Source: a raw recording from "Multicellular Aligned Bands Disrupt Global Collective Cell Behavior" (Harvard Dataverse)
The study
The authors confine primary pig aortic valve interstitial cells to microcontact-printed circular collagen islands, nominally 400 µm across, on polyacrylamide gels of about 20 kPa, and study how the cells behave as a group over days in culture. The cell type is inferred from the paper; the files are unlabelled.

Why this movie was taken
It is one of many untreated islands imaged about daily; other experiments in the deposit are time-lapses and calcium depletion. This island is in standard medium (DMEM, 10% FBS). Grey is 10x phase contrast, about 1 µm per pixel (inferred); no fluorescent marker is shown. There are four frames: culture day 1 (0 h, about 24 h after seeding), day 2 (27.4 h), day 3 (50.8 h) and day 4 (80.1 h). Single cells cannot be followed between frames. The island was relocated and cropped each day, so focus, optical contrast and position vary; any black margin is outside the camera field. Each frame was divided by its smoothed background, then shown at one fixed contrast. Per the paper, medium was changed every 48 h and a caspase dye (not shown) was added before imaging.

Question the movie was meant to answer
How do the arrangement, shape and density of cells on a confined circular island change, if at all, over four days of culture?

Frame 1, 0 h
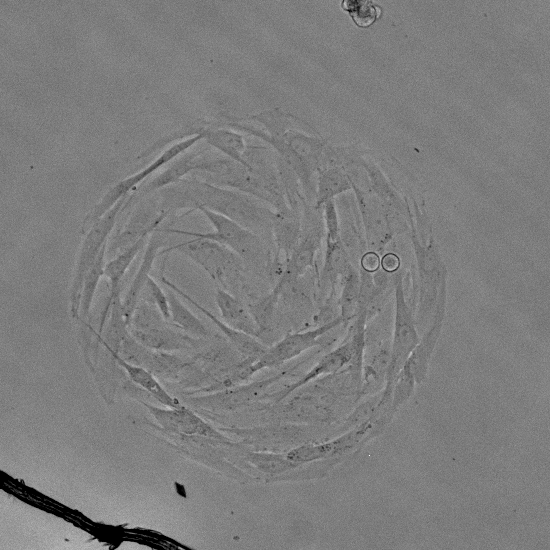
Valve interstitial cells are the fibroblast-like cells that maintain the collagen-rich matrix of the aortic valve leaflet. Here they grip a printed collagen disc through integrin adhesions and pull on the soft gel beneath with actomyosin. The surrounding polyacrylamide offers almost no ligand, so the disc boundary acts as a fence. In other confined spindle-cell cultures, such as 3T3 fibroblasts on printed circles, cells at such an edge turn parallel to it [PMC8478414], and neighbours can pass that orientation inward by contact and crowding. The daily images test whether this order, along with cell shape and number, builds up, holds or breaks down as the group proliferates, contracts or loses cells.

After about a day, the cells have attached and spread across the disc as a thin layer that is not yet fully closed: left of centre, and probably near the flanks, smooth windows between cells look like bare substrate, the largest roughly 45 µm long. Long, tapered cells already follow much of the rim, so the boundary is guiding them. Farther in, cells curve in a loose swirl, but some cross at steep angles, and the middle holds broad, flat, poorly aligned cells. Two round cells sit side by side over the sheet, either daughters of a recent division or loosely attached or dying cells; one image cannot decide. No spread cells occupy the surrounding gel, so confinement is holding.

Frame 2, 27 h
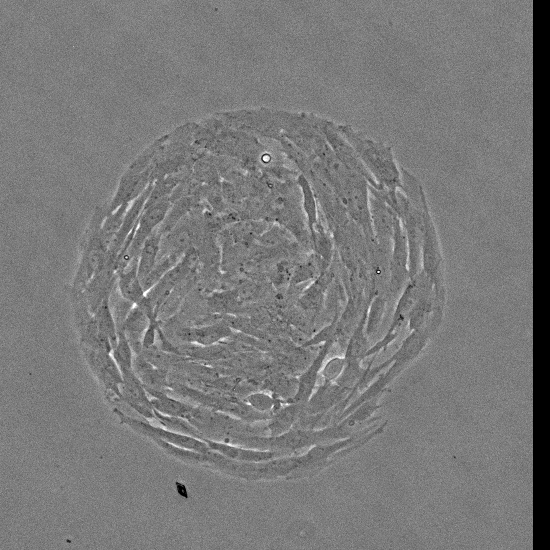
The valve cells are closing their sheet and ordering it more clearly around the disc, with the edge as their template. The large window left of centre on day 1 is now occupied by granular cells, leaving only small pockets such as one on the left flank, so coverage has risen. Narrow, tapered cells now lie several rows deep along the lower rim and up both flanks, so alignment reaches farther inward than on day 1; the top rim, made of broad cells, lags behind. Proliferation probably adds crowding that makes neighbours line up, though sharper focus also makes cell borders easier to see, and I cannot count divisions. The middle remains a patchwork of broad cells with mixed orientations, where the boundary's influence is weakest.

Two swollen, oval cells with bright margins sit within the lower sheet, perhaps rounding for mitosis or losing adhesion. The earlier round pair is gone from its position, its fate unknown.

The disc keeps its overall size, but at the lower right the margin has straightened and drawn in by about 20 µm, leaving a small notch ending in a free cell tip. Because cells reached the full radius there on day 1, actomyosin tension pulling them off the edge probably explains this better than missing collagen; the remaining rim still holds.

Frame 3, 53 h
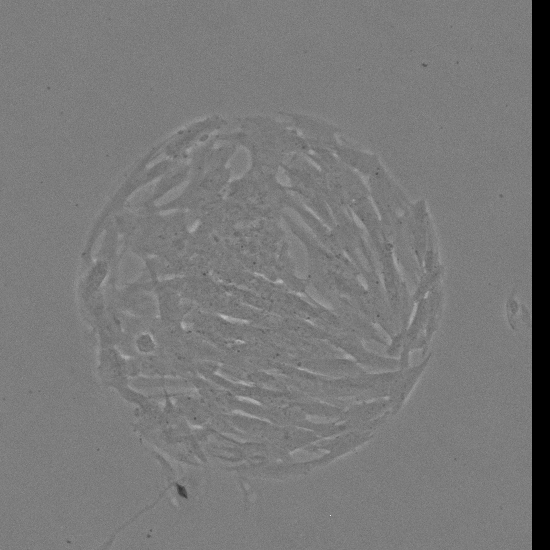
The group has reorganised from mostly circumferential order into long cells spanning the disc, so the swirl that seemed to be spreading inward on day 2 did not consolidate. Across the middle and lower half, cells now run nearly parallel, and with those from above they fan together toward the lower right rim. Edge guidance survives as a thin outer band around most of the disc, and is weakest where the fan meets the lower right rim and along the lower left. Elongated contractile cells tend to align with neighbours and with shared tension, so a common axis has probably outcompeted edge guidance in the interior; the daily gap hides how.

Smooth spaces, apparently cell-free or covered only by very thin cell, have opened on the left, near the top and between cells of the fan, and the lower left margin has drawn inward. Contraction or cell loss could explain both; lower contrast prevents a density comparison. The lower right notch has closed: cells again reach the full radius there behind a taut, straight edge, so the site can still support adhesion. A rounded cell on the left may be dividing or detaching.

Confinement now leaks slightly: a long process leaves the lower left edge, a shorter one leaves the bottom edge, and a spread cell sits on the gel to the right.

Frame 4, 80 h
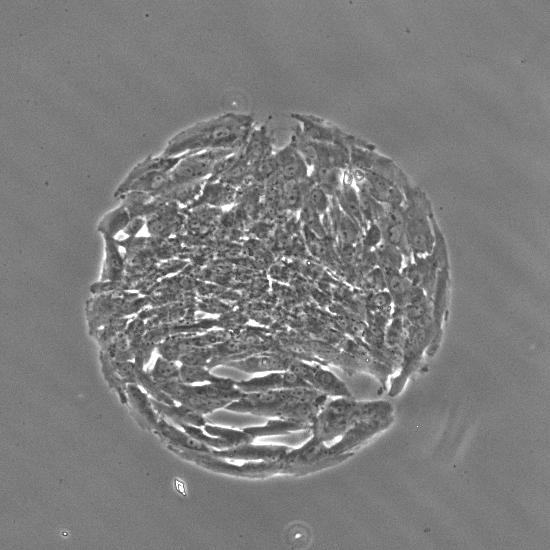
The valve cells keep a shared axis through the middle and lower half, though it has turned by roughly 20 degrees to run almost straight across, and the sheet is splitting along it. Lens-shaped openings now separate parallel cells in the lower half, and the taut lower right edge has given way to a cleft about 50 µm deep between the right flank and the lower band. The cleft lies where the day 3 fan met the rim. The top rim has a new notch, and the left edge is scalloped, drawn in by up to about 25 µm. Actomyosin tension probably pulled neighbours apart where junctions or matrix adhesions were weak; local cell loss could contribute.

Order has weakened on the right: the long fan of day 3 is now largely a mosaic of broad, polygonal cells, while the right and bottom rims still mostly follow the edge. On the left, edge order is largely lost and transverse cells run into the margin end-on. Most of the upper and left spaces have refilled, by spreading, migration or division. The centre looks crowded and granular, possibly layered, but sharper optics prevent a density comparison.

Escape was not sustained: the outlying cell and both processes are gone, perhaps withdrawn or washed away.

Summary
Valve interstitial cells grip the collagen disc, pull on it with actomyosin and align with both its edge and one another. The ligand-poor gel largely confines them, so shape and order reflect competition between edge guidance, neighbour contact and shared tension. At 0 h (day 1), a thin layer with at least one bare window had cells following much of the rim and a loosely swirled, disordered middle. By 27 h, that window had filled and narrow cells lay several rows deep along the lower rim and flanks, while the lower right margin had drawn in by about 20 µm. By 51 h, long cells ran across the middle and lower half and fanned toward a restored lower right rim; a thin outer band still followed the edge, smooth spaces had opened, and processes and an outlying cell lay on the gel. By 80 h, the axis persisted but had turned by roughly 20 degrees, and lens-shaped openings, a lower right cleft and a top notch broke the sheet, while much of the right became polygonal. Contraction outpacing local adhesion probably explains the breaks; cell loss remains possible.

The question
The movie answers this partly. Arrangement clearly changes: a rim-following swirl (0 h) becomes stronger circumferential order (27 h), then a common axis with a fan (51 h), then a mixture of transverse bands, partial rim order and polygonal patches with gaps (80 h). Shape changes regionally, with narrow cells prominent at 27 h, long spanning cells at 51 h and broad polygonal cells on the right at 80 h. Coverage rose from 0 to 27 h, but cell density is unresolved: 80 h looks most crowded, but focus and contrast differ, nuclei cannot be counted throughout, and layering is possible. Daily gaps hide mechanisms. Three other untreated islands also developed a common axis, already strong on day 2, so the axis is not peculiar to this island, though here it came a day later; one of the three had an irregular outline.

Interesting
The lower right rim fails, heals and fails again: a notch at 27 h, a full-radius taut edge at 51 h, a cleft at 80 h. Cells reached that rim at 0 and 51 h, which argues against a permanent lack of ligand. The cleft lies near the end of the 51 h axis, where the fan converged, and in all three other islands late gaps also opened at ends of the common axis. Stress concentrated where aligned cells meet the edge is therefore a plausible cause; in models of epithelial sheets, defects in cell orientation concentrate stress and can open holes [PMC13469578]. The 27 h notch preceded the axis and the top notch lies off it, so this cannot explain every break. Labelled collagen plus traction microscopy would test it.

At 80 h, the lower openings run parallel to the cells, suggesting that side-to-side cohesion is weaker there than cohesion along the axis. Confidence is moderate, because cell loss could leave similar gaps. Time-lapse with cadherin staining and laser cuts along and across the axis would test it.

Transverse cells already occupied the lower middle at 27 h, where circumferential and transverse directions coincide. They may have seeded the day 3 axis, although that axis was tilted about 25 degrees from them. This is a guess from one island; nuclear tracking and orientation maps every few minutes, with and without mild myosin inhibition, could show whether alignment spreads from there.

